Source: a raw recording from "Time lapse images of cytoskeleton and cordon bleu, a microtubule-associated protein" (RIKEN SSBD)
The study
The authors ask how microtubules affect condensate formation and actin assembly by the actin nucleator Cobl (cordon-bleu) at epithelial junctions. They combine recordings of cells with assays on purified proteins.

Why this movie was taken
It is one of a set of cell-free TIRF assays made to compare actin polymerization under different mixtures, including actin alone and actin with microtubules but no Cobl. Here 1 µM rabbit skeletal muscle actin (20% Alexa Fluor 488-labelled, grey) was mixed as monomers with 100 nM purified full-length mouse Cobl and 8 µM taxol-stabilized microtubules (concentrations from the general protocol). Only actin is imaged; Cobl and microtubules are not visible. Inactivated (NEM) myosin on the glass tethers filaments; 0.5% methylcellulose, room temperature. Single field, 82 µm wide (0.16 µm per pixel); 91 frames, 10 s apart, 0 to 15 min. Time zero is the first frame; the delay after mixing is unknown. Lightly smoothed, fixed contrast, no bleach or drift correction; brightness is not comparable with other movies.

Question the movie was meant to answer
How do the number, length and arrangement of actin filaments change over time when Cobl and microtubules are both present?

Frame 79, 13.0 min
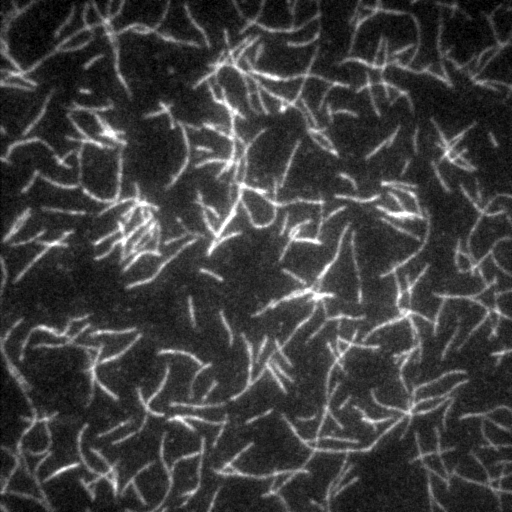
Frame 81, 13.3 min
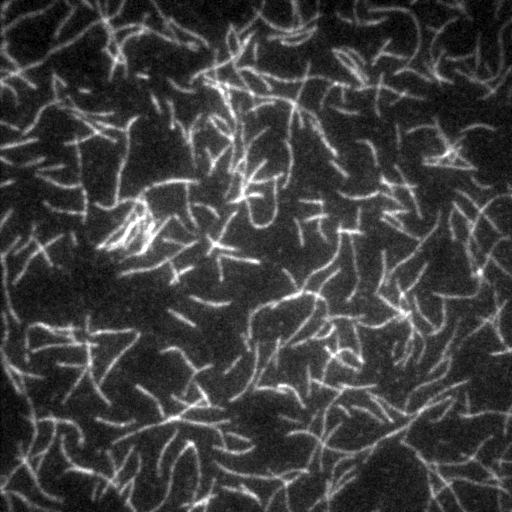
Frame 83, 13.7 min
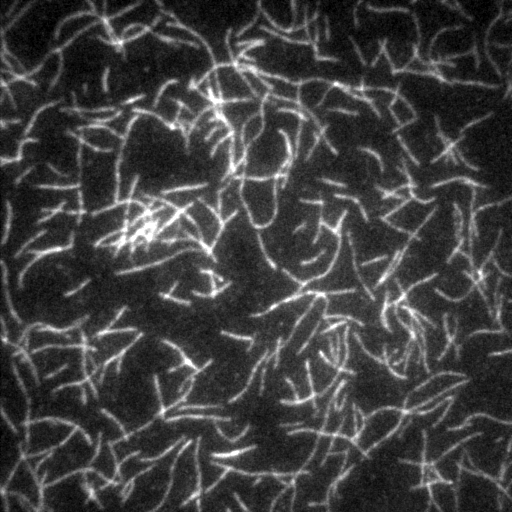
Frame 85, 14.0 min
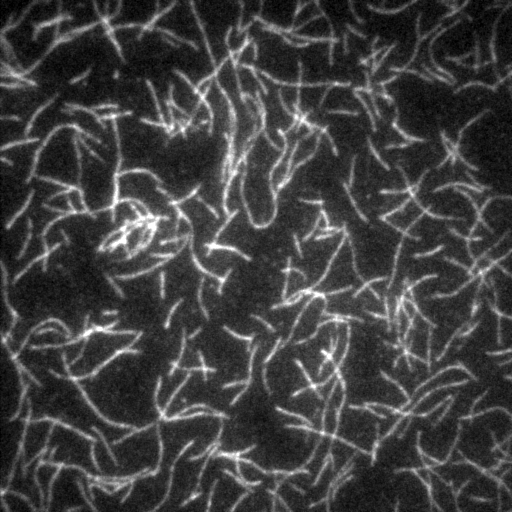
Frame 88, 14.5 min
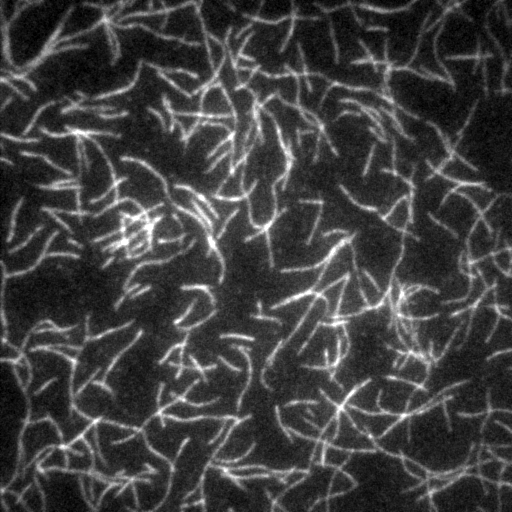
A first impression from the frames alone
Short filaments pack into a spindle- or ring-shaped body with curved filaments along its edge, like a fluid actin droplet. Seen: the cluster stays compact, roughly 8-10 µm across, while its interior switches between near-parallel, meshed, ring-like and fan packing within 10-20 s. Curved filaments repeatedly line its boundary (cap at 13.0-13.3 min, oval ring at 14.0, strand beneath at 14.8). Known: short filaments with weak cross-linkers can form liquid, spindle-shaped tactoids, and condensates can bend filaments along their rim. Inference: cohesion with fluid internal order and a curved edge could mean a tactoid, or filaments at the edge of an unseen Cobl condensate. Methylcellulose depletion or a sticky glass patch could look the same.

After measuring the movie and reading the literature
Crowded actin patch without clear droplet signs
A crowded patch of actin filaments about 10 µm across is really there, but it behaves no more like a fluid droplet than the rest of the field, and a sparser patch of similar enrichment also forms in one of two movies with actin alone.

What could not be tested comes first. Cobl and microtubules were not imaged, and no movie without Cobl reaches the filament density of this one, so a hidden Cobl body is not excluded. In its favour, a round mesh with an arched top is seen in 2 of 3 Cobl-plus-microtubule movies and 0 of 3 movies without Cobl, and in the second of these, filaments near the edge run along it more than at 99% of random centres.

The patch itself is real: roughly 10-13 by 7-9 µm, fixed in place, about 1.9 times the flat-corrected field, visible in single frames and not caused by drift, saturation or repeated frames. It begins some six minutes before the reported interval, when a long filament anchors and shorter ones settle around it; projections show spots that hold still. It thickens until about 12.3 min, then keeps pace with the field.

The droplet-like features weaken on measurement. The cap is not re-formed: one arc of 4.7 µm radius arrives at frame 78 and is still there at frame 91. Edge-parallel order is at the 91st percentile of random centres and reverses further out. Internal alignment equals that of random places, and its direction stays between 113 and 161 degrees. The interior is no more mobile than the rest of the field at 10 s sampling. That fits pivoting on tethers better than flow, though the tethers are inferred.

One of two actin-alone movies (ctrl1) makes a patch of similar enrichment, up to 1.98-fold, with about half the filament in the field and, by eye, bent filaments at its edge. It is sparser, made of brighter bundles, and not a round mesh; its enrichment later falls to 1.65 while the main cluster's does not. The other actin-alone movie is too sparse to use. So crowding needs no Cobl; the mesh shape remains uncontrolled.

The best reading, at about 70%, is ordinary: tethered filaments, held flat and weakly drawn together by methylcellulose, pile up around early anchored ones, and a longer one is pinned in a curve. The nearest opened paper (PMC2443286) shows methylcellulose at 0.2% and above bundling actin without crosslinkers, at higher actin concentration and in bulk. Actin rings in VASP droplets need a droplet; none is visible, and the raised background inside the patch is no greater than in ctrl1. What is left as new is a loose round arrangement in two movies, cause untested. A Cobl-specific body gets about 7%. The source paper could not be found in the open collection.

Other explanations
1. Methylcellulose depletion making a cohesive, tactoid-like cluster (about 15% as main cause; likely contributes). For: 0.5% exceeds the 0.2% bundling threshold seen at 9.5 µM actin (PMC2443286); bright bundles in ctrl1. Against: nematic order not raised and no lasting spindle shape or axis; actin here is 1 µM.
2. Unseen Cobl condensate or Cobl crosslinking gathers or bends filaments (about 7%). For: round mesh in 2 of 3 Cobl+MT movies and 0 of 3 without Cobl; MT_cobl3 edge order at the 99th percentile; steady enrichment in the main cluster. Against: similar enrichment in actin alone; edge order in the main cluster at the 91st percentile only; the arc is one lasting structure; the darkest pixels inside are 2.0-2.2x the field's, no more than in ctrl1 (2.0-2.6x), so no extra glow. Not excluded.
3. Sticky or myosin-rich glass patch, or filaments caught on a surface microtubule (about 7%, overlaps the main explanation). For: fixed place, persistent spots. Against: nothing distinctive at the site in the mean of frames 1-40. Microtubules are not imaged.
4. Imaging artefact (about 1%): smoothing and fixed contrast cannot make a patch that grows over minutes; no drift, duplication or relevant saturation.

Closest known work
Nearest opened: PMC2443286 (passages): methylcellulose at 0.2% and above bundles F-actin (9.5 µM) with no crosslinker. Same: actin in methylcellulose of this range. Differs: bulk gels, more actin, bundles rather than a loose surface mesh. Left as new: only the loose round arrangement with a bent edge filament, in 2 movies, cause untested.
PMC11009352 (opened, passages): shells, rings and disks of actin in VASP droplets; rings when filaments exceed the droplet diameter. Same: curved filaments at an edge. Differs: known droplets; none is seen here.
PMC13039813 (opened, passages): rings and discs in deformable VASP droplets; same comparison.
PMC10216264 (opened, passages): TIRF of single actin filaments in crowders kept below the bundling range; method context only.
Crosslinked actin tactoids: remembered lead; search did not return the primary paper, so not tested.

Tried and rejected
A per-frame noise threshold undercounted dense fields; replaced by one fixed threshold per movie, which still differs between movies because contrast is set per movie. The skeleton null undercounts overlaps. The intensity null gave main-movie peaks of 3.0-3.7 against random medians of 3.0-4.2, but at vignetted corners or another cluster, not at this patch, so it carries little weight. A first temporal correlation had the cluster at 0.46 at 60 s, 0.28 elsewhere; with a tighter high-pass and rotated baseline it fell to the 62nd-80th percentile, so greater persistence is not claimed. MT_cobl3 has 23 repeated frames and was left out of temporal analysis; repeats also mean its 4-frame edge score is not over evenly spaced times. Cluster centres were picked for density and compared with random centres, not density-matched ones. Very low nematic order in MT_cobl3 (0.11) and ctrl1 (0.17), both below their random 5% level, shows the clusters differ from one another.
PROCESSING: the patch and arc are visible in single frames, so projection or averaging did not create them. Minimum projections favour static objects, and picking one cluster from a field of several favours a striking shape.

